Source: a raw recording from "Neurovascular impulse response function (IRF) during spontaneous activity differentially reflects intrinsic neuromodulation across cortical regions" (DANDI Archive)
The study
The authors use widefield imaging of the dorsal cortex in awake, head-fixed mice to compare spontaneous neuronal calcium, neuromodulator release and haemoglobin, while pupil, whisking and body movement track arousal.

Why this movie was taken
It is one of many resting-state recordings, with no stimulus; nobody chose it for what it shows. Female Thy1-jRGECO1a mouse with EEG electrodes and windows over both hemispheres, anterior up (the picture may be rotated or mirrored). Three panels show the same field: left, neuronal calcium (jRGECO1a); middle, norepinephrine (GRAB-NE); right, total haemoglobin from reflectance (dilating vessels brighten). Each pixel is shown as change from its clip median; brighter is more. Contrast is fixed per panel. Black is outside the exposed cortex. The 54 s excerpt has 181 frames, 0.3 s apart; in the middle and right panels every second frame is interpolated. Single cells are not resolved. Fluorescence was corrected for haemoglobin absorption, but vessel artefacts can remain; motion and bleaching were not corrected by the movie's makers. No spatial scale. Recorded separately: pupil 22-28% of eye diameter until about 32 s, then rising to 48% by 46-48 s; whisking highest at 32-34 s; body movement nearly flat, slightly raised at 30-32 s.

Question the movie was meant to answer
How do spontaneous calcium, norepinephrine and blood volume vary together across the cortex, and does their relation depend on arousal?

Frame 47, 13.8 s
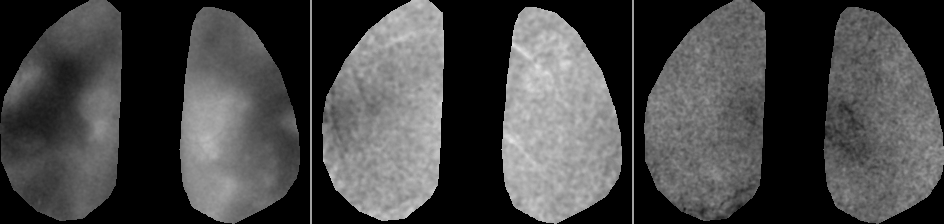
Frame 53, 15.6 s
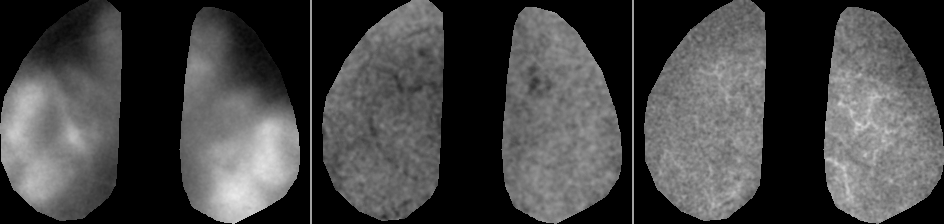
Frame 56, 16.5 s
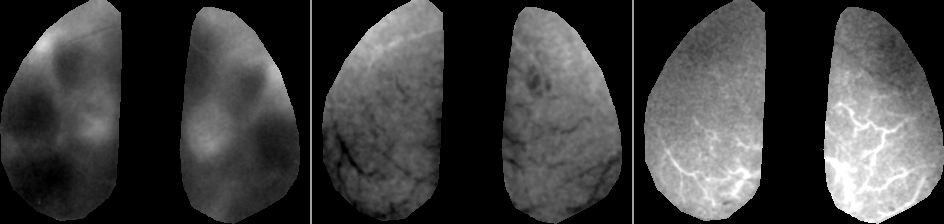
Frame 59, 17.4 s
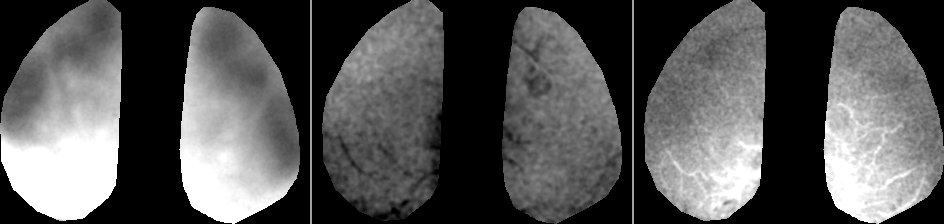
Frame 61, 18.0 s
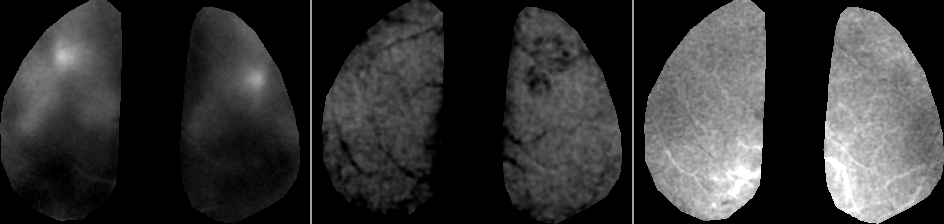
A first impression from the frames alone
The low-norepinephrine stretch may be a drowsy or NREM-like bout ended by a micro-arousal. Seen: from about 14 to 33 s GRAB-NE is low, blood volume is mostly high, and neurons alternate large bilateral bursts with near-total silences (18.0, 21.6, 24.6, 27.0 s). The pupil is small and shrinking until about 32 s. Whisking, a GRAB-NE surge and a fall in blood then end the stretch, and whole-cortex calcium swings shrink. Established: head-fixed mice often doze, and in NREM sleep norepinephrine drifts slowly, opposes blood volume and rises at micro-arousals. Inference: part of this 'awake resting' clip may be sleep-like. The inverse NE-blood relation would then be a sleep-wake feature rather than graded waking arousal. The notes never considered this.

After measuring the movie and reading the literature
A possible doze within an "awake" mouse recording
For about 19 seconds one supposedly awake mouse had low norepinephrine, slightly raised brain blood volume, a tiny pupil and abrupt see-saw swings of cortical activity, then roused for at least 20 seconds; drowsiness or very light sleep would explain it, but brain-wave data were not available and quiet wakefulness is not ruled out.

What could not be tested comes first. Whether the mouse slept needs EEG, EMG or eye video, and none was supplied. What follows is one bout in one movie.

The low-norepinephrine stretch is real. From 14 to 33 s GRAB-NE averages -1.26% dF/F, against +0.30 before and +0.53 after, and blood volume is raised in 90% of samples. Calcium jumps abruptly between bursts and silences: 23 jumps above 3% in 63 intervals, then 1 in 71 after the arousal. Pupil is 22-24%, whisking minimal. At 33-34 s, just after whisking and body movement rise, NE surges and blood volume falls. Among five working-sensor movies this one has the largest sustained NE drop (-1.71 v -0.43 to -1.02), blood rise (+0.83 v at most +0.43 uM) and jump contrast (2.03 v at most 1.27).

Several measurements go against a simple sleep reading. Near-silent frames are not special: 12 of 181 here, but 10 of 181 in a moving mouse with a large pupil. Calcium jumps were as large before 14 s, and their contrast is not significant by circular shift. Small pupil does not bring large swings in the four other movies. The blood rise is about 0.8 uM, against roughly 32 uM in scored NREM. Low whisking lasts 18-22 s, at the edge of the >20 s immobility rule. Strong resting fluctuations also occur in mice treated as awake.

I therefore give drowsiness or light NREM-like sleep about 55%, scorable NREM about 25%, quiet wake about 38%. The ending is not a micro-arousal, which lasts under 15 s; this one outlasts the 20 s left in the clip.

The reader's broad inference fails: in the same mouse's other run NE-blood opposition is nearly equal with small and large pupils (-0.81, -0.74), and here its fast part does not change. Inverse NE-blood appears in 4 of 5 working-sensor movies and not in the one mutant-sensor movie.

Processing could contribute. Haemoglobin leakage may deepen the NE trough (spatial-residual r -0.54), though subtracting it leaves -0.87 v +0.40. Whole-cortex averaging hides an anterior-posterior gradient. Sampling every third calcium frame forbids frequency claims, but the amplitude contrast survives subsampling and averaging. The 54 s excerpt contains only one transition, and median subtraction removes absolute levels.

Nearest known work, opened, is Turner 2020 (PMC7758068): blood volume rises into NREM and falls on waking. Adding NE and cortex-wide calcium to one unscored bout is all that is left as new.

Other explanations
1. Quiet, relaxed wakefulness, about 38%. For: strong slow variance in prolonged rest with small pupil is reported in awake mice (PMC10592480; its authors also suggest slow-wave-sleep-type activity as a source); HbT rise small; near-silent frames also occur in the moving Thy1_306 mouse. Against: the size of the joint NE, HbT and jump shift, unmatched in 4 other movies. Deciding test (EEG/EMG) not available.
2. Haemoglobin leakage makes the NE trough: about 5% as whole cause, likelier as contributor. For: zero lag, spatial-residual r -0.54, dark vessels in the NE panel, other movies also -0.19 to -0.36 in 3 of 4. Against: vessel-scale r -0.05; removing the spatially estimated leak leaves -0.87 v +0.40; mutant has the opposite sign, though in another mouse and strain; parenchyma falls as much as vessels. The 34 s NE surge is less secure: removing 1.2% per uM abolishes it, but that slope is near-circular.
3. Bleaching, motion, lamp or frame artefact, about 2%: NE recovers; shifts within 15-33 s are at most 0.2 px, with a 2 px positive control recovered; no duplicated frames. Motion across the arousal itself was not measured.
4. Aliasing: affects calcium frequency. The contrast survives 0.6 s subsampling (SD 1.9/2.7/1.1 and 1.7/2.0/1.1) and 0.9 s averaging (1.1/1.3/0.8).

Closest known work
Nearest: PMC7758068 (opened; Turner 2020): head-fixed mice often sleep; HbT rises into NREM and falls quickly on waking. Same direction; theirs is EEG/EMG-scored, many mice, far larger, no NE sensor and not cortex-wide. What is left as new here: NE and cortex-wide calcium alongside blood in one unscored bout.
- PMC8802326 (opened): "awake" head-fixed neurovascular data contain sleep; open eyes, small pupil, still whiskers. The same concern.
- PMC13524380 (opened): GRAB-NE with EEG/EMG; rising NE accompanies micro-arousals (<15 s). No haemoglobin.
- PMC10592480 (opened): widefield calcium plus haemodynamics, larger fluctuations at rest/small pupil; no NE.
- PMC11177117 (opened): imaging system with jRGECO1a, GRAB-ACh, pupil; methods.
- PMC12828892 (opened): LC-NE, pupil, EEG in awake mice.
- PMC11209646 (abstract only): voltage and haemodynamics v arousal.
Hauglund 2025, Kjaerby 2022 and Yuzgec 2018 were seen only as citations.

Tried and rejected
- "Silences are nearly absent elsewhere" (my first draft): rejected, Thy1_306 has 10 of 181 v 12 of 181.
- Circular-shift test of calcium jumps: not significant (p 0.12, 0.06).
- Small pupil as a general cause of large swings: fails in the 4 other movies.
- Spectral peak at 1.5 Hz as delta: rejected, aliasing.
- Leak subtraction: at most part of the trough.
- Registration with positive control: no motion within 15-33 s; not run across 33-35 s.
- Pixel SD ratio gave NaN and was not used.

